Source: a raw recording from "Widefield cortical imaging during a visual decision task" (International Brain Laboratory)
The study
Head-fixed mice turn a wheel to report the side of a visual grating whose contrast varies between trials, while calcium-dependent fluorescence is imaged live across the dorsal cortex by widefield microscopy.

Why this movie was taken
It is one excerpt among similar recordings from several mice, not chosen for what it shows, so it may be uneventful. Left panel: fluorescence under 470 nm light. Right panel: the same view as change from the excerpt's mean (mid-grey none, white +6%, black -6%). It is not corrected for blood flow, so brightness can reflect blood as well as calcium. One contrast is used for the whole movie. 417 frames cover 0 to 40.0 s (about 0.1 s apart). Scale, orientation and mouse line are not recorded. Grating onsets (side, contrast; outcome): 2.7 s (right 100%; reward 3.1), 6.6 (right 100%; reward 6.9), 9.5 (right 25%; reward 9.7), 12.4 (right 12.5%; reward 12.6), 15.2 (left 6.25%; reward 15.4), 19.8 (left 12.5%; error 21.4), 25.3 (right 12.5%; reward 25.5), 29.5 (right 25%; reward 29.9), 32.9 (left 6.25%; error 33.3), 36.9 (right 0%; reward 37.2), 40.0 (right 0%; outcome after the excerpt).

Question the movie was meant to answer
Does fluorescence across the dorsal cortex change during the task, where and when, and is any change related to gratings or outcomes?

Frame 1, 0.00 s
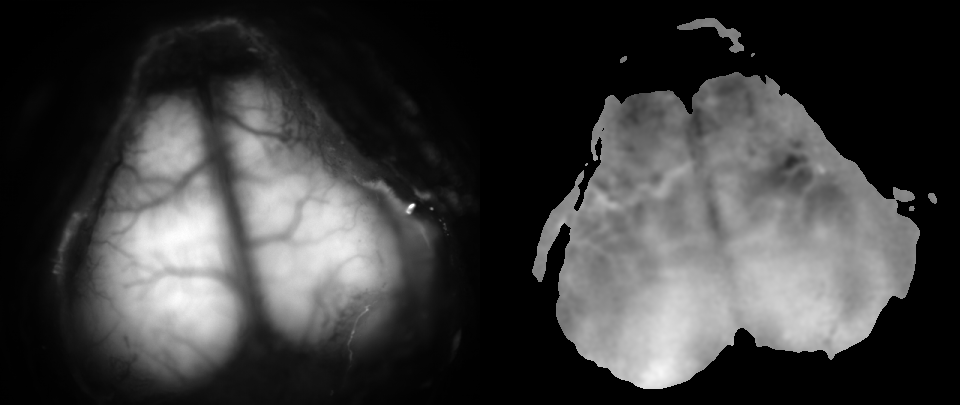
We are looking down on both hemispheres of a mouse's dorsal cortex, where excitatory input depolarises neurons, calcium enters, and a calcium-dependent indicator brightens. Each pixel pools many cells and their processes, probably weighted toward superficial layers. The tapering end with the dark bulb-like area is probably anterior, so frontal and motor cortex would lie there, somatosensory cortex behind and to the sides, and visual and retrosplenial cortex at the broad end. Haemoglobin absorbs the light, so the midline sinus and branching surface vessels look dark, and local increases in blood volume can dim the signal. In other work, gratings first activate the visual cortex opposite the stimulus, while wheel turns, licking and arousal engage much of the cortex. The task tests whether such responses appear here and whether they scale with contrast or follow outcome.

The mouse is now 2.7 s before the first listed grating, yet the cortex is not uniform: posterior cortex sits above its excerpt mean in both hemispheres, most strongly at the back of one, while frontal areas are near or below theirs. This may be ongoing activity or an earlier trial's aftermath. A pale vessel across one hemisphere and a dark patch beside vessels in the other suggest blood or slight brain movement also contributes.

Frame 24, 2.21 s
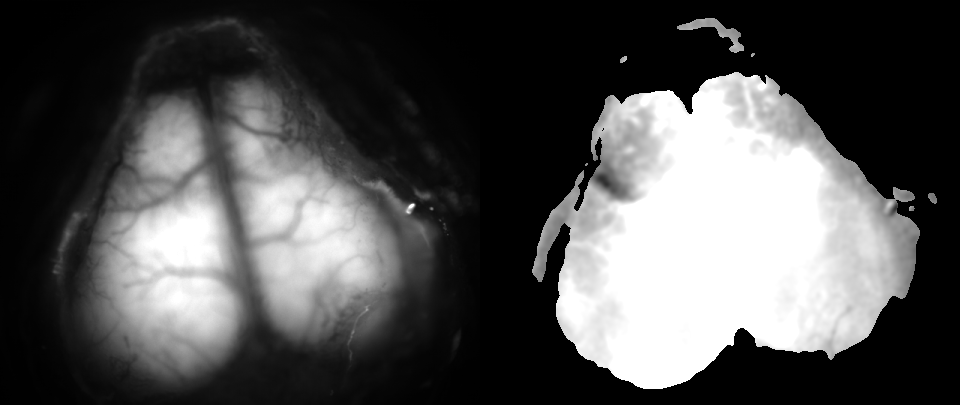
The cortex enters a widespread activation before the first grating, so this rise cannot be a response to it. Mid-cortical areas, probably somatomotor, dip at 0.38 s. A patch in one hemisphere's mid-lateral cortex then brightens by 1.44 s, its counterpart across the midline joins by 1.83 s, and by 2.21 s most of both hemispheres exceeds the +6% display ceiling. The fluorescence itself puts the leading patch about 13% and its counterpart about 8% above their means. The outer flank of the hemisphere that led, and the frontolateral cortex of the other, lag behind. Near-bilateral recruitment starting in somatomotor territory fits a body movement with rising arousal, which engages much of the cortex in other work, but no behaviour is shown here.

Blood changes too. The midline sinus drops about 8% at 0.77 s while neighbouring tissue barely changes, and it and its draining veins are brighter by 1.15 s. In the last 0.1 s the sinus jumps from about 16% to 27% above its mean and medial cortex brightens with it, so the final medial spread is probably largely venous. A shift in venous blood or slight brain movement could do this, perhaps as the mouse moves. The mid-lateral patches grew beforehand and spread well beyond vessels, so there calcium probably contributes strongly.

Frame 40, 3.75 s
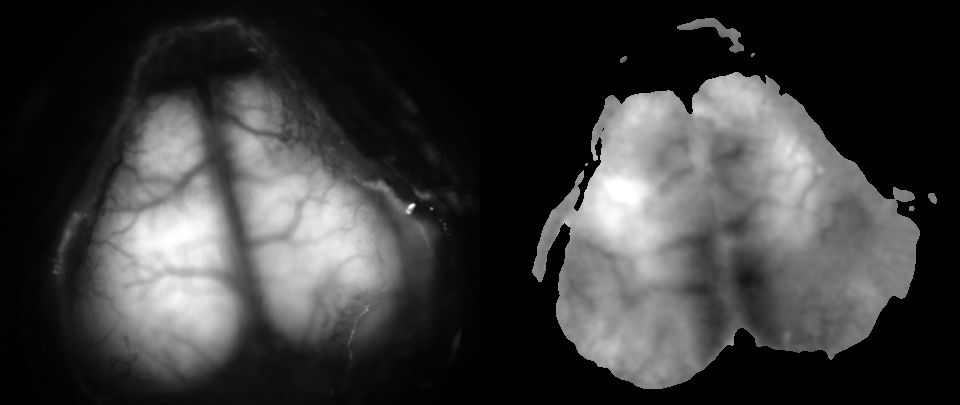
The broad activation contracts into somatomotor cortex, then largely ends after the first reward. By 2.50 s, still before the grating, strong signal has retreated to a mid-lateral patch in each hemisphere, continuing to the posterior pole in one. That pole, probably visual cortex, is already about 7.5% above its mean when the right 100% grating appears at 2.7 s. It rises briefly to 9% at 2.88 s while the opposite pole keeps falling, then declines to 6% by 3.27 s. A one-sided visual response would look like this, but the bump is small and rides on prior activity, so one trial cannot establish it.

The mid-lateral patches outlast the posterior signal. Frontolateral cortex in one hemisphere starts climbing between grating and reward, and by 3.46 s, after reward at 3.1 s, frontal cortex brightens on both sides. This is consistent with wheel turning and then licking, though neither is shown. By 3.75 s, only lateral and frontolateral areas remain clearly raised, while medial posterior cortex, probably retrosplenial, falls below its mean. Reduced activity or delayed blood inflow could explain this, and darker draining veins support a blood contribution. The sinus's repeated swings within tenths of a second suggest pulsation or motion, making a single movement-linked venous shift at 0.77 s less certain.

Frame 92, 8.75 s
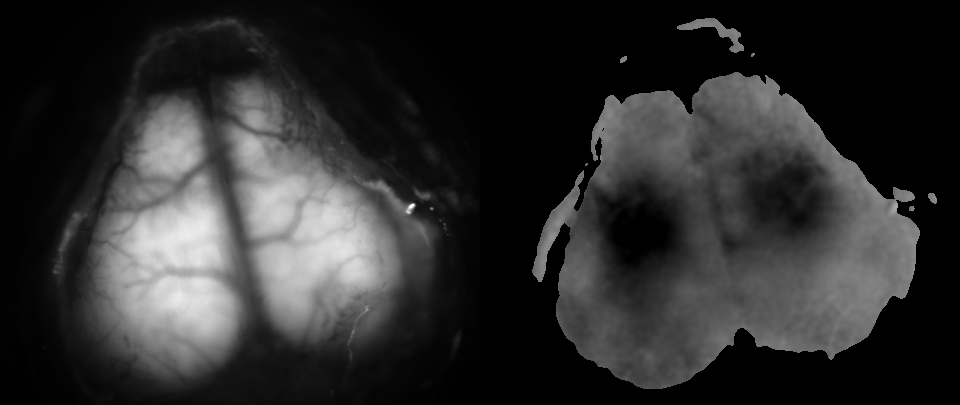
Somatomotor cortex surges between trials, re-engages around the second one, then falls to its lowest level so far. First, medial and posterior cortex sink to about -5% at 4.04 s, 0.9 s after reward, while the mid-lateral patches dip only slightly. Activity then rebounds with no trial event nearby: by 5.00 s both patches stand 6 to 7% above their means and frontal and posterior cortex about 5%. The patches stay raised at 6.25 s, before the right 100% grating at 6.6 s. The sinus flashes through this rebound (4.23 to 5.10 s), starting when nearby tissue changes little, which is most likely blood or motion.

Frontolateral cortex turns upward around the grating and gains 7 to 10 points by 7.12 s, just after reward. The mid-lateral patch in the hemisphere that lagged in the first surge now exceeds the ceiling, while a smaller frontolateral spot brightens opposite. Frontolateral activity outlasts the rest at 7.88 s, resembling the first trial and probably reflecting wheel movement, licking or arousal. After the grating, one posterior pole holds steady while the other dips to about -2.6% by 6.92 s. The gap between them widens as it did on the first trial, but without a clear rise, so a visual response remains unproven.

By 8.75 s both patches are deeply dim, largely where they were bright at 6.25 s. Quieter neurons and delayed blood inflow could both contribute; the smooth, paired troughs do not follow large vessels.

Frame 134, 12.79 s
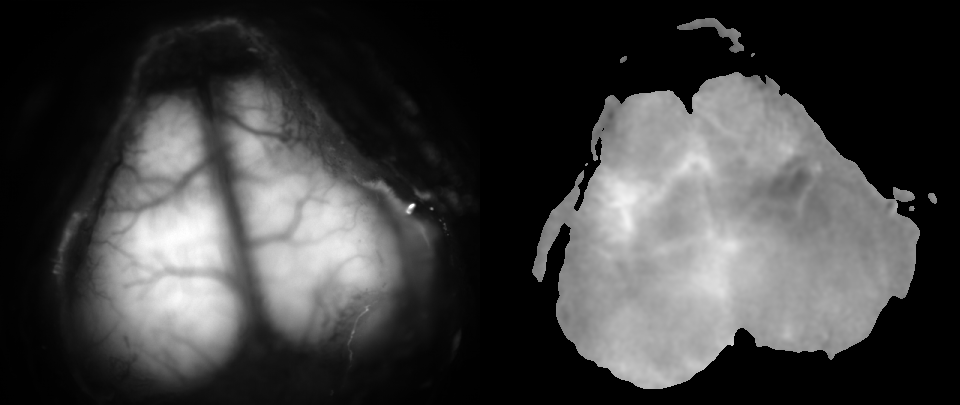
Somatomotor cortex now alternates between a low state before gratings and a higher one around the trial. Both mid-lateral patches pass the -6% floor, bottoming near 9.13 s at about -10% and -8%, and are already easing by 9.42 s, just before the right 25% grating. By 10.10 s, after reward, they are almost back to their means and frontolateral cortex is raised. They sink again by 10.77 s and ease slowly; by 12.79 s, after the 12.5% trial's reward, one is above its mean and the other still slightly below.

A swing of 8 to 9 points from trough to near mean within 0.8 s is fast for blood volume alone, so reduced calcium probably contributes strongly to these troughs, weakening the delayed-inflow explanation. In this task the mouse must hold the wheel still for 400-700 ms before each grating (PMC12408363); quiet, then movement or licking, would fit.

Posterior cortex behaves differently. Medial posterior cortex, probably retrosplenial, brightens on both sides of the midline to about 5% at 9.81 s and falls to -4% by 10.19 s. Broader posterior cortex brightens bilaterally by 12.12 s, before the grating, and is lower at 12.79 s. After the 25% grating one posterior pole climbs from -4.5% to about +1%, several points more than its counterpart, but from a pre-existing dip, so a visual response remains unproven. Bright vein-shaped streaks at 12.12 and 12.79 s indicate blood or motion.

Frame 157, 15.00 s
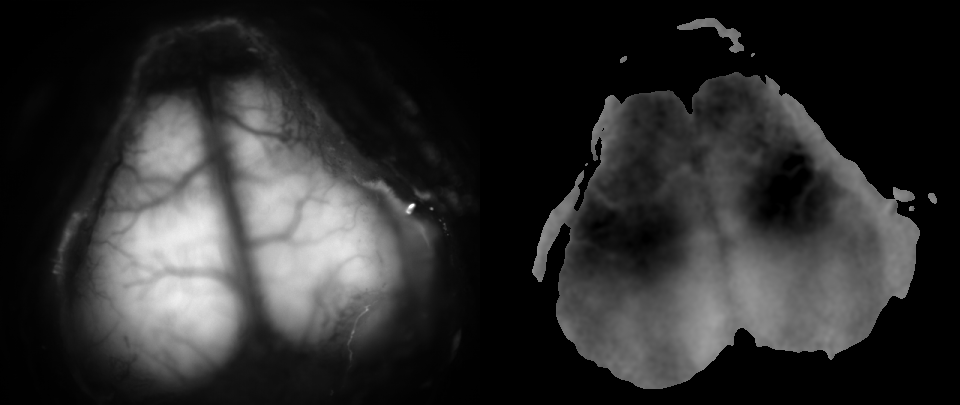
Frontolateral cortex brightens briefly around reward, as in each earlier rewarded trial, then somatomotor cortex falls back into its low state. At 13.17 s, about 0.6 s after reward, the lateral flank of one hemisphere rises strongly and its counterpart more weakly, while medial cortex back to the probable retrosplenial area drops below its mean. A similar pairing followed the earlier rewards, which favours a recurring state around reward, perhaps licking, though none is shown.

By 13.56 s the flank has faded and both mid-lateral patches are dim. They recover partly by 14.23 s, then plunge between 14.62 and 15.00 s to about -6 and -7%, with frontal cortex now dimming too while posterior cortex stays near its mean. This speed and regional selectivity again favour falling neuronal calcium, with blood possibly adding. The trough arrives just before the 15.2 s grating, fitting quiet waiting, but the earlier dip and rebound between trials show that my simple low-before, high-around-trial alternation was too tidy.

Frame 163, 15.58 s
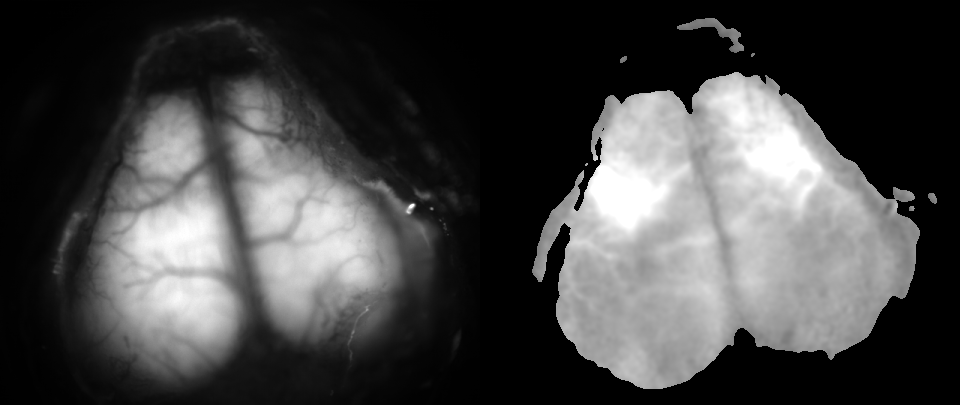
Somatomotor cortex swings from its trough to strong activation within about 0.4 s, and the swing starts before reward. The mid-lateral troughs are already easing at 15.19 s, essentially at grating onset and too early to be driven by it. By 15.29 s a focus appears in one hemisphere's frontolateral cortex, in front of and lateral to the trough. It grows until 15.48 s, and by 15.58 s a large patch there and a counterpart opposite reach the ceiling. Because the focus precedes reward at 15.4 s, preparing or executing the wheel turn is a likely source; licking or arousal may add to the later bilateral surge. This corrects my reading of frontolateral activity as mainly post-reward.

Posterior cortex dips around grating onset, then rises diffusely on both sides. The faint left grating (6.25%) evokes no visible one-sided visual focus. The sinus darkens relative to rising tissue and vessel outlines sharpen, so blood or motion contributes, but the fast patches mostly suggest calcium.

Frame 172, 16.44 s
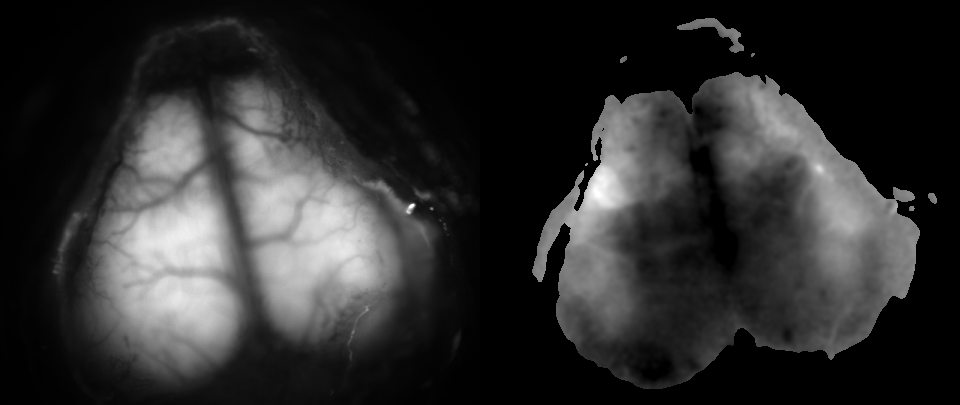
The cortex leaves its trial-linked activation and returns to the pattern of raised lateral and low medial areas seen after the earlier rewards. Frontolateral activity fades quickly in one hemisphere. In the other it contracts to a small lateral focus that stays at the ceiling until 16.35 s, almost 1 s after reward, perhaps sustained by licking or continued movement. Behind these areas, both mid-lateral somatomotor patches sink again from about 16.15 s.

Medial posterior cortex, probably retrosplenial, dips separately. It darkens on both sides of the midline at 15.87 s, falls to about -6 to -7% at 15.96 s and has recovered most of that by 16.15 s. A brief loss of neuronal activity is possible, since the sinus stays low while this tissue recovers, but a blood shift or movement beside the large venous sinuses could also contribute. Between 16.35 and 16.44 s medial cortex drops abruptly together with the sinus, which again suggests blood or motion, so speed alone is weaker evidence for calcium than I suggested earlier.

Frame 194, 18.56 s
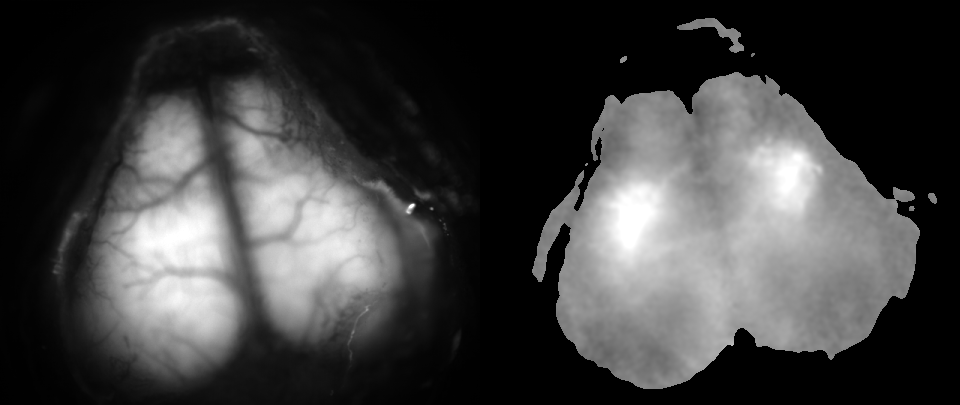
Somatomotor cortex swings from a post-reward trough to strong paired activation with no grating or outcome in between, so this rise must come from ongoing behaviour or internal state. First, the lateral-high, medial-low pattern peaks: at 16.83 s a trough at the floor spans medial cortex back to the probable retrosplenial area, while both frontolateral flanks brighten. One posterior pole sinks to a similar depth. The trough's spread well beyond the sinus makes reduced activity more plausible than my previous note allowed, though blood could still add.

Medial tissue recovers only partly by 17.12 s and dips again at 17.50 s, when the paired mid-lateral patches are also still at about -5%. From then the patches climb steadily, by about 10 points in a second: medial tissue reaches its mean first, at 17.69 s, the patches cross theirs just before 18.0 s, and by 18.56 s distinct foci within or beside the former troughs reach the ceiling. Such local, bilateral growth beyond vessels suggests calcium, perhaps driven by limb or wheel movement. The next grating comes 4.4 s after the last reward, later than in earlier trials; movement breaking the quiet wait could explain that.

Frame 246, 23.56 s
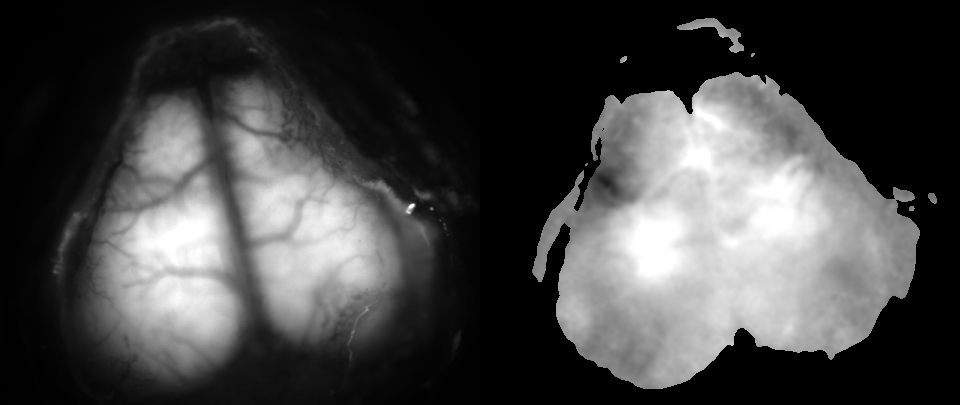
The somatomotor surge peaks between trials at about 9 to 11% near 19.0 s, with most of both hemispheres raised, and has weakened by 19.42 s, before the left 12.5% grating at 19.8 s. The lateral-high, medial-low pattern then appears without reward, so my "post-reward" label was too narrow. By 20.19 s both frontolateral flanks are raised and medial posterior cortex, probably retrosplenial, is slightly low, 1.2 s before any outcome. The medial dip is over by 20.38 s, but the flanks climb to about 7.5% and stay raised until nearly 21.0 s. Preparing or making the slow wheel response could produce this, and no distinct one-sided visual focus appears.

Around the error at 21.4 s, the cortex takes a different course. Both mid-lateral patches start rising at about 21.25 s, before the error, so it cannot have triggered them; completing the wheel turn is likelier. They stay strong through 23.56 s, when most medial and posterior tissue has joined, while parts of frontolateral cortex fall below their mean. Lack of licking for water, together with continued limb movement or arousal, might prolong this, but it is one error and no behaviour is shown.

The midline sinus swings from ceiling to floor between 21.92 and 22.69 s while the patches stay raised, so blood or brain movement contributes there, perhaps as the mouse moves.

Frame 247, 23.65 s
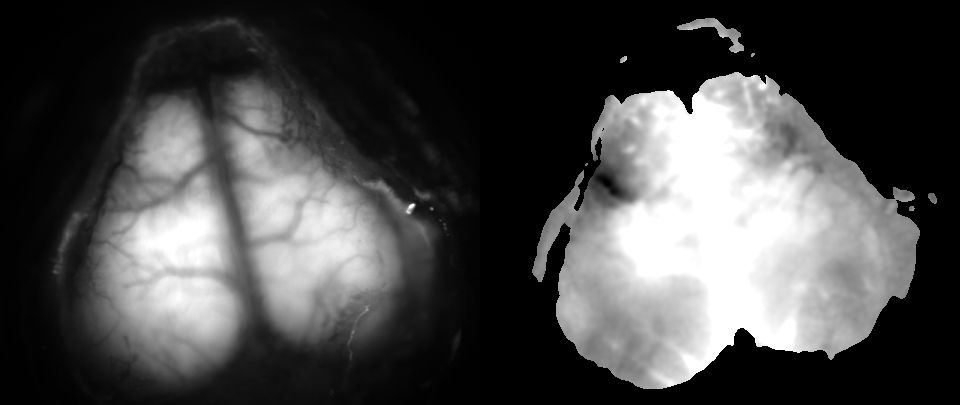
The cortex brightens abruptly along its whole midline, about 2.3 s after the error and 1.6 s before the next grating, so neither event times it closely. Within 0.1 s a continuous band from frontal cortex to the probable retrosplenial area passes the ceiling, reaching beyond the sinus and merging with the still-active somatomotor patches. Lateral and posterolateral cortex changes far less.

A sudden fall in venous blood, or movement of the brain towards or away from the camera as the mouse moves, probably explains most of this. The sinus jumps from about 5 to 7% to 16 to 23% above its mean, whereas tissue about one sinus-width away gains only 2 to 4 points and passes the ceiling because it was already raised. Small bright spots and vein-like streaks appear in frontal and posterior tissue. The vessel pattern does not slide sideways measurably, which favours a blood change over lateral motion, although the dark spot beside the lateral vessels in one hemisphere deepens at the same time and may reflect local movement. The somatomotor patches hardly share the jump; raised beforehand, they remain the better evidence of neuronal activity.

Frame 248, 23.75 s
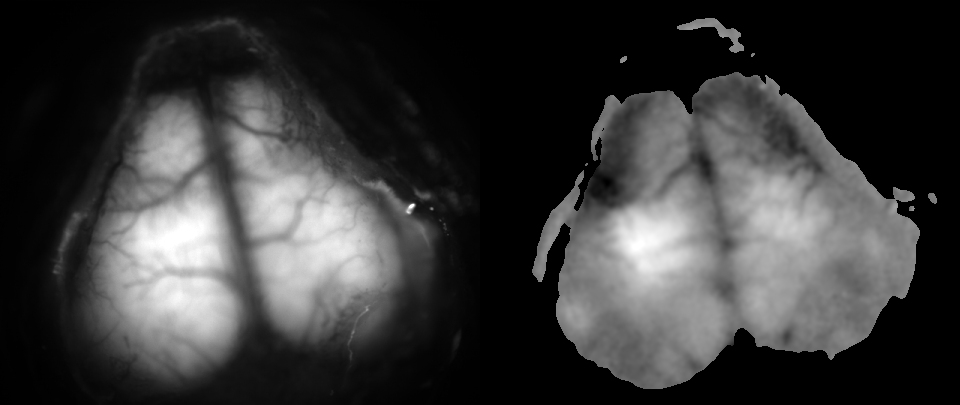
The cortex loses its midline brightening within 0.1 s, while somatomotor activity continues unevenly. The sinus and its draining veins go from the ceiling to below their means, and the tissue beside them returns to near or slightly above its own. A calcium signal usually outlasts the spiking behind it, and common indicators take longer than this to decay over such a wide area. The band was therefore mostly a brief blood shift or brain movement, and gives little support for a burst of medial motor or retrosplenial calcium.

With the band gone, one mid-lateral patch remains close to the ceiling, about 5% above its mean, so neurons there are probably still active about 2.3 s after the error. Its counterpart, nearly as bright before the flash, drops from about 6% to 2.5% in the same step, so the paired activity is now lopsided; blood in the overlying veins, which darken here, could account for part of that drop. Frontolateral cortex is below its mean on both sides, continuing the post-error pattern. The dark spot beside the lateral vessels persists within this wider dimming, so only its sharp change at the flash points to motion.

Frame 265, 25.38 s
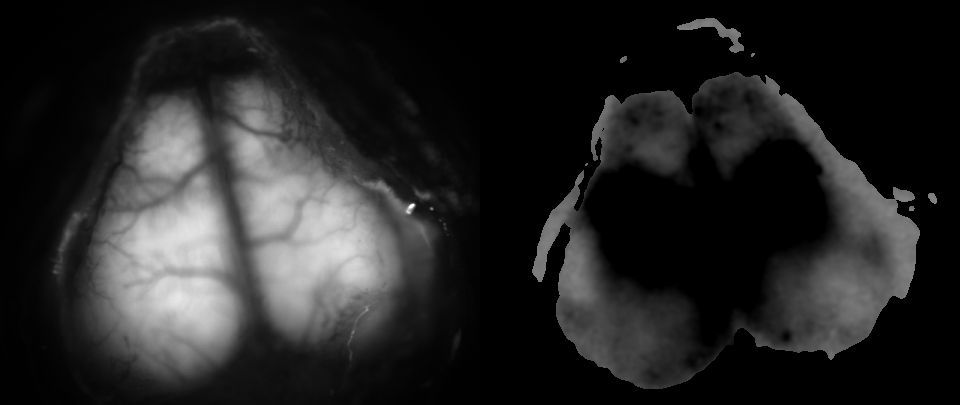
Somatomotor cortex passes from its sustained post-error activation into the broadest trough I have noted so far, before the right 12.5% grating can act. Both mid-lateral patches surge again at 24.04 s, shrink by 24.33 s and fade to near or below their means by 24.81 s. Paired troughs then reach the floor by 25.10 s, covering much of the former patches and reaching into frontolateral cortex. By 25.38 s they have merged across the midline. The grating at 25.3 s is too recent to explain the fall, and the reward is still to come. Posterior visual and lateral cortex dim far less.

The fall is mostly regional and paired, about 15 points in a second, which favours neurons falling quiet, probably as the mouse stops moving and holds the wheel, though no behaviour is shown. Blood inflow after some 3 s of activity probably deepens it: the fluorescence itself bottoms at about -11% in the patches, and the sinus is darker still, near -13%. The final step at 25.38 s, when the troughs merge, also dims frontal and posterior cortex, so a wider blood or motion change contributes there. Medial posterior cortex darkens around the sinus at 24.62 s, then partly recovers by 24.81 s, so blood or brain movement probably contributes there too.

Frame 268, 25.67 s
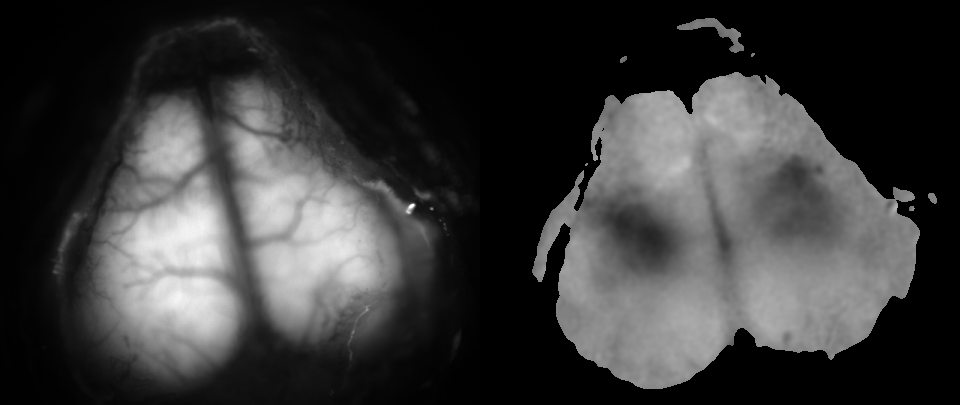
The cortex climbs out of its deep trough within 0.3 s, as it did around the 15.2 s trial. Medial tissue recovers first, by 25.48 s, leaving two separate somatomotor troughs at the floor. The rise thus starts at or just before the 25.5 s reward, too early to be a response to it. A reward only about 0.2 s after the grating means the wheel was already turning, so movement and arousal probably drive much of the recovery.

Frontal and posterior cortex pass slightly above their means by 25.67 s, while both mid-lateral patches lag below theirs, one more deeply. Unlike at 15.29 s, no frontolateral focus leads. Posterior cortex rises diffusely on both sides, so the grating evokes no distinct one-sided visual response.

The sinus stays at the floor until 25.58 s beside recovering tissue, so sinus blood alone cannot explain the rise, though a field-wide blood or motion change may add. The midline merging I noted at 25.38 s was brief and is weak evidence for medial neurons falling quiet; the lasting mid-lateral troughs are better evidence.

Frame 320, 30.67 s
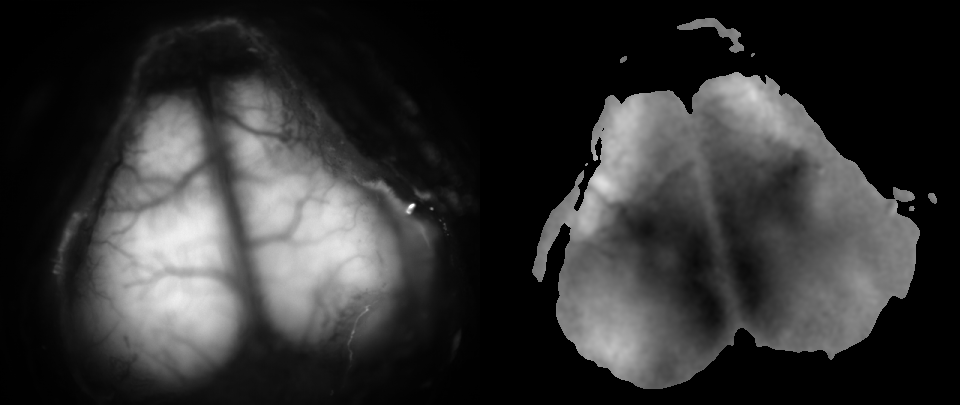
Medial cortex, probably retrosplenial, drops to the floor by 25.96 s, about 0.5 s after the 25.5 s reward, while the frontolateral flanks are raised. By 26.54 s the trough spans somatomotor, retrosplenial and posterior areas, most extensively in one hemisphere. Quieter neurons plus blood inflow could explain this; the sinus is about as dark. The midline and vein-shaped flash at 27.31 s again suggests blood or brain movement.

By 28.17 s somatomotor and posterior cortex are broadly raised while frontolateral cortex is low, mainly in one hemisphere. This resembles the pattern I contrasted with reward after the error, so it is not error-specific; limb movement or arousal between trials is a better guess.

Frontolateral cortex then reverses, joining a brief general peak at 28.85 s and staying raised, most in one hemisphere, as medial and somatomotor cortex fall. This lateral-high, medial-low pattern is established by 29.23 s, before the right 25% grating at 29.5 s, so neither grating nor reward can have started it. Within the trial the flanks rise further from about 29.7 s, just before the 29.9 s reward, to a peak at 30.19 s, about 10% on one side, as the medial trough briefly clears. By 30.38 to 30.67 s the medial trough is back beside a relatively brighter sinus, favouring a change within tissue. One posterior pole gains a few points while the other falls after the grating, too ambiguous to call visual.

